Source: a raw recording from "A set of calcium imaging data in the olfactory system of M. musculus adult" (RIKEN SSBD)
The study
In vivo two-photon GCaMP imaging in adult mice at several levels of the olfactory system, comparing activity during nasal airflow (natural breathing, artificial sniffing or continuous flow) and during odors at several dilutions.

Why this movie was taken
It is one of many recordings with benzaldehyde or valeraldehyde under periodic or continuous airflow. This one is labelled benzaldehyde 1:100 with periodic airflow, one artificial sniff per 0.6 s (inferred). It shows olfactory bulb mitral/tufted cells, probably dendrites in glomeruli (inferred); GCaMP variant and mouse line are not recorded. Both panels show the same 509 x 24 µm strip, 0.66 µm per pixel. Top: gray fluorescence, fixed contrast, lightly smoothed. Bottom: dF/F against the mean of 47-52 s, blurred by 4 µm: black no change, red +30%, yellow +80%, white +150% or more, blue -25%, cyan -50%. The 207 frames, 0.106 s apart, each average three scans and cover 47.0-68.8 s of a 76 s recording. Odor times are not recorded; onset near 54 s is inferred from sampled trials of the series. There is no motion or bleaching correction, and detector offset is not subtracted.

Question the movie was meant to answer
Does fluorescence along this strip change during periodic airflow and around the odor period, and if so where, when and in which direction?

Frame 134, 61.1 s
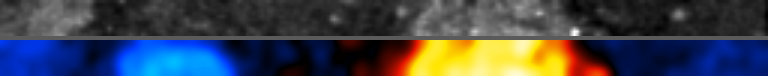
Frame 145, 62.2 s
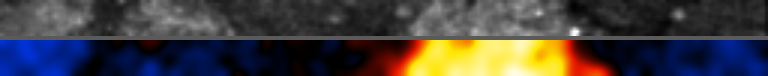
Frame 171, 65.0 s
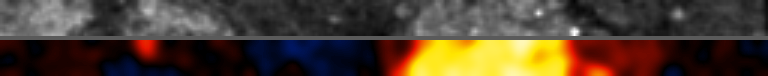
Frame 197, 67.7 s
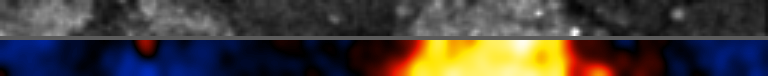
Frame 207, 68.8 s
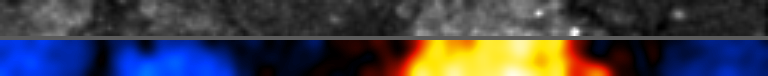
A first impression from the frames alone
One odor-driven glomerulus holds a nearly flat calcium plateau for about 8 s after its sniff-locked drive ends. Frames: from 61.1 to 68.8 s this territory stays at about +80–100%. The equally driven nearer middle glomerulus is back at baseline, and the outer glomerulus still follows each sniff. The notes measured only about ±4% sniff ripple on the plateau, against swings of tens of percent during odor. The territory was brighter during odor, so indicator saturation does not explain the flatness. Knowledge: mitral and tufted cells can show slow metabotropic glutamate depolarization and prolonged odor responses. Inference: the glomerulus switches from input-following to self-sustained activity, perhaps through mGluR1, dendritic glutamate and electrical coupling among sister cells. Odor retained in mucus or slow receptor deactivation could also give tonic input. According to the earlier summary, the plateau recurs with benzaldehyde under continuous airflow but not with valeraldehyde, which also excites this glomerulus. That makes a purely intrinsic property of these cells less simple.

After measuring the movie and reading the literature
One smell-map unit stays on after odor ends
In one strip of mouse olfactory bulb, one unit of the smell map stayed calcium-bright for at least 8 s after benzaldehyde pulses in all three benzaldehyde trials examined, first dipping and then climbing back, while an even more strongly driven neighbor fell silent within about half a second; whether the nose or the bulb keeps it on is untested.

A glomerulus is where sensory axons of one receptor type meet mitral and tufted dendrites. In this strip two neighboring glomeruli answer ten benzaldehyde pulses strongly. When the pulses stop, the nearer one (G3) reaches baseline within about half a second. The farther one (G4) stays bright for the rest of the clip, at least 8 s, at about half its odor peak and without measurable decline (-0.4 %/s). G3 was driven harder, and its 0.13 s decay shows that the indicator can report a rapid fall. Of 20 clearly excited glomerulus-trials in five movies, only three persist: G4 in each of three benzaldehyde trials. That is one glomerulus.

The flatness does not repeat. Under continuous airflow the plateau loses about 40% within the clip in both trials. It is absent in both valeraldehyde trials, but valeraldehyde drives G4 only about a third as strongly, so odor identity and drive strength cannot be separated.

Two details change the reader's account. First, in three of three trials G4 dips after the last pulse and then re-rises. In the periodic trial it falls to 44% of plateau, below the last odor troughs, and returns within about 0.3 s; under continuous flow the dip is shallow. Second, in that periodic trial the small ripple is still tied to air pulses, but its phase is about 163 degrees (+/-11) from an outer glomerulus with which it was aligned before and during odor. G4 is therefore not cut off from airflow. Another glomerulus without a plateau, G2, shows the same shift, so the shift is not a signature of the plateau.

The cause is untested: no opened movie shows sensory axons or nasal odor. I lean to continuing sensory input, from retained benzaldehyde or slow receptor deactivation, with inhibition at offset (about 45%). Recovery to a steady level and faster loss under continuous air fit. The silent G3 and the shifted ripple speak against it unless G4's receptor is more sensitive and inhibition or dilution is added. Self-sustained activity among sister cells is nearly as likely (about 37%); known tufted-driven mitral depolarizations last about 1.5 s in slices, and main-bulb mitral cells do not usually sustain firing after current steps.

The nearest paper opened, PMC13066794, reports long post-odor activity in mouse glomeruli, anticorrelated with the odor response. Here the excited glomerulus stays excited. The 2013 afterimage paper and the probable source paper (Iwata 2017) could not be read and may contain this. It is a new case of a known kind. Sensory-axon imaging or a nasal odor trace during the plateau would decide.

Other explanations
1. Self-sustained activity in the glomerulus (mGluR1, NMDA, tufted-to-mitral excitation, gap junctions), about 37%. FOR: whole-glomerulus, weak following of sniffs, only under the strongest G4 drive; long-lasting depolarizations exist in slices. AGAINST: those last about 1.5 s; a self-holding state must survive a drop to 44% of plateau; ordinary main-bulb mitral cells show after-hyperpolarization, not sustained firing, after current steps; G3 reaches a higher absolute peak without holding. The reader's switch from input-following to self-sustained activity is not demonstrated.

2. Network disinhibition or rebound at offset, about 15%. FOR: re-rise after a dip; G2 is suppressed during the plateau in 2 of 3 trials (120, 121); the shifted ripple shared by G2 and G4 could be network inhibition locked to other glomeruli. AGAINST: in 123 G2 recovers from about 61.5 s while G4 stays flat; G4 was excited during odor.

3. Indicator, saturation, focus, display or motion artefact, under 3%. AGAINST: G3 decay 0.13 s in the same frames, G4 odor peaks about twice the plateau, shift at most 0.3 px, three trials agree.

4. Valeraldehyde absence due to weaker drive alone: not excluded.

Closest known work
NEAREST OPENED: PMC13066794: mitral/tufted dendrites in glomeruli, Thy1-GCaMP6f mice, 5 s odors. Same: tissue, method and odor-specific activity after offset. Differs: there population ON and OFF patterns are anticorrelated; here the strongly excited glomerulus stays excited. Left as new: a same-sign plateau in one glomerulus, after a dip and return, with an airflow ripple of shifted phase (last item in one trial, shared by G2).

Patterson, Lagier and Carleton 2013, PMC3761593: tried, not open. By title and citation, post-odor activity persists in the bulb as an 'odor afterimage'. It may already contain same-sign persistence.

PMC6175855 (opened): a few mitral signals outlast light drive of one glomerulus; neuropil follows the stimulus closely.

PMC6597857 (opened): artificial inhalation; mitral responses outlasting any sensory input; single-inhalation timescale.

PMC12044044 (opened): tufted cells evoke NMDA-dependent mitral depolarizations of about 1.5 s, slice.

PMC4294165 (opened): sustained firing in accessory-bulb, not main-bulb, mitral cells.

PMC5960692 (opened): fly post-odor calcium at three levels, receptor axons included.

PMC4219419, PMC3578271, both opened: slow mitral dynamics; OFF responses. PMC5719977 (opened): odor backgrounds; does not address this.

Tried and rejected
Slow indicator (G3 decays in 0.13 s); clipping and saturation; drift or jitter (at most 0.3 px in x; a sniff-locked apparent x shift of 0.11 px exists in 123 only and may come from intensity change; uniform phase across G4 columns argues against edge motion); repeated frames (minimum difference 0.020, median 0.029); one bright cell; reciprocal switching with G2 (fails in 123); phase shift as unique to the plateau (fails: G2 shows it too).

RAW DATA HANDLING. Averaging three scans gives 0.106 s frames, about 5.6 per air pulse, too fine to flatten a ripple that is plainly seen during odor. No projection is involved. The excerpt hides the end of the plateau. Light smoothing cannot make a territory-wide difference between G3 and G4.

POSITIVE CONTROL. The phase measure recovers the visible sniff-locking of G1 and G6 and finds no comparable G4 ripple under continuous flow (0.002-0.003).

AGAINST OR AWKWARD. G5 in 123 keeps 0.014 of a 0.019 odor mean, but that is about one baseline SD (0.015) and beside G4, so it was not counted. The pre-odor G4 ripple is small (0.0068, 45% of variance).

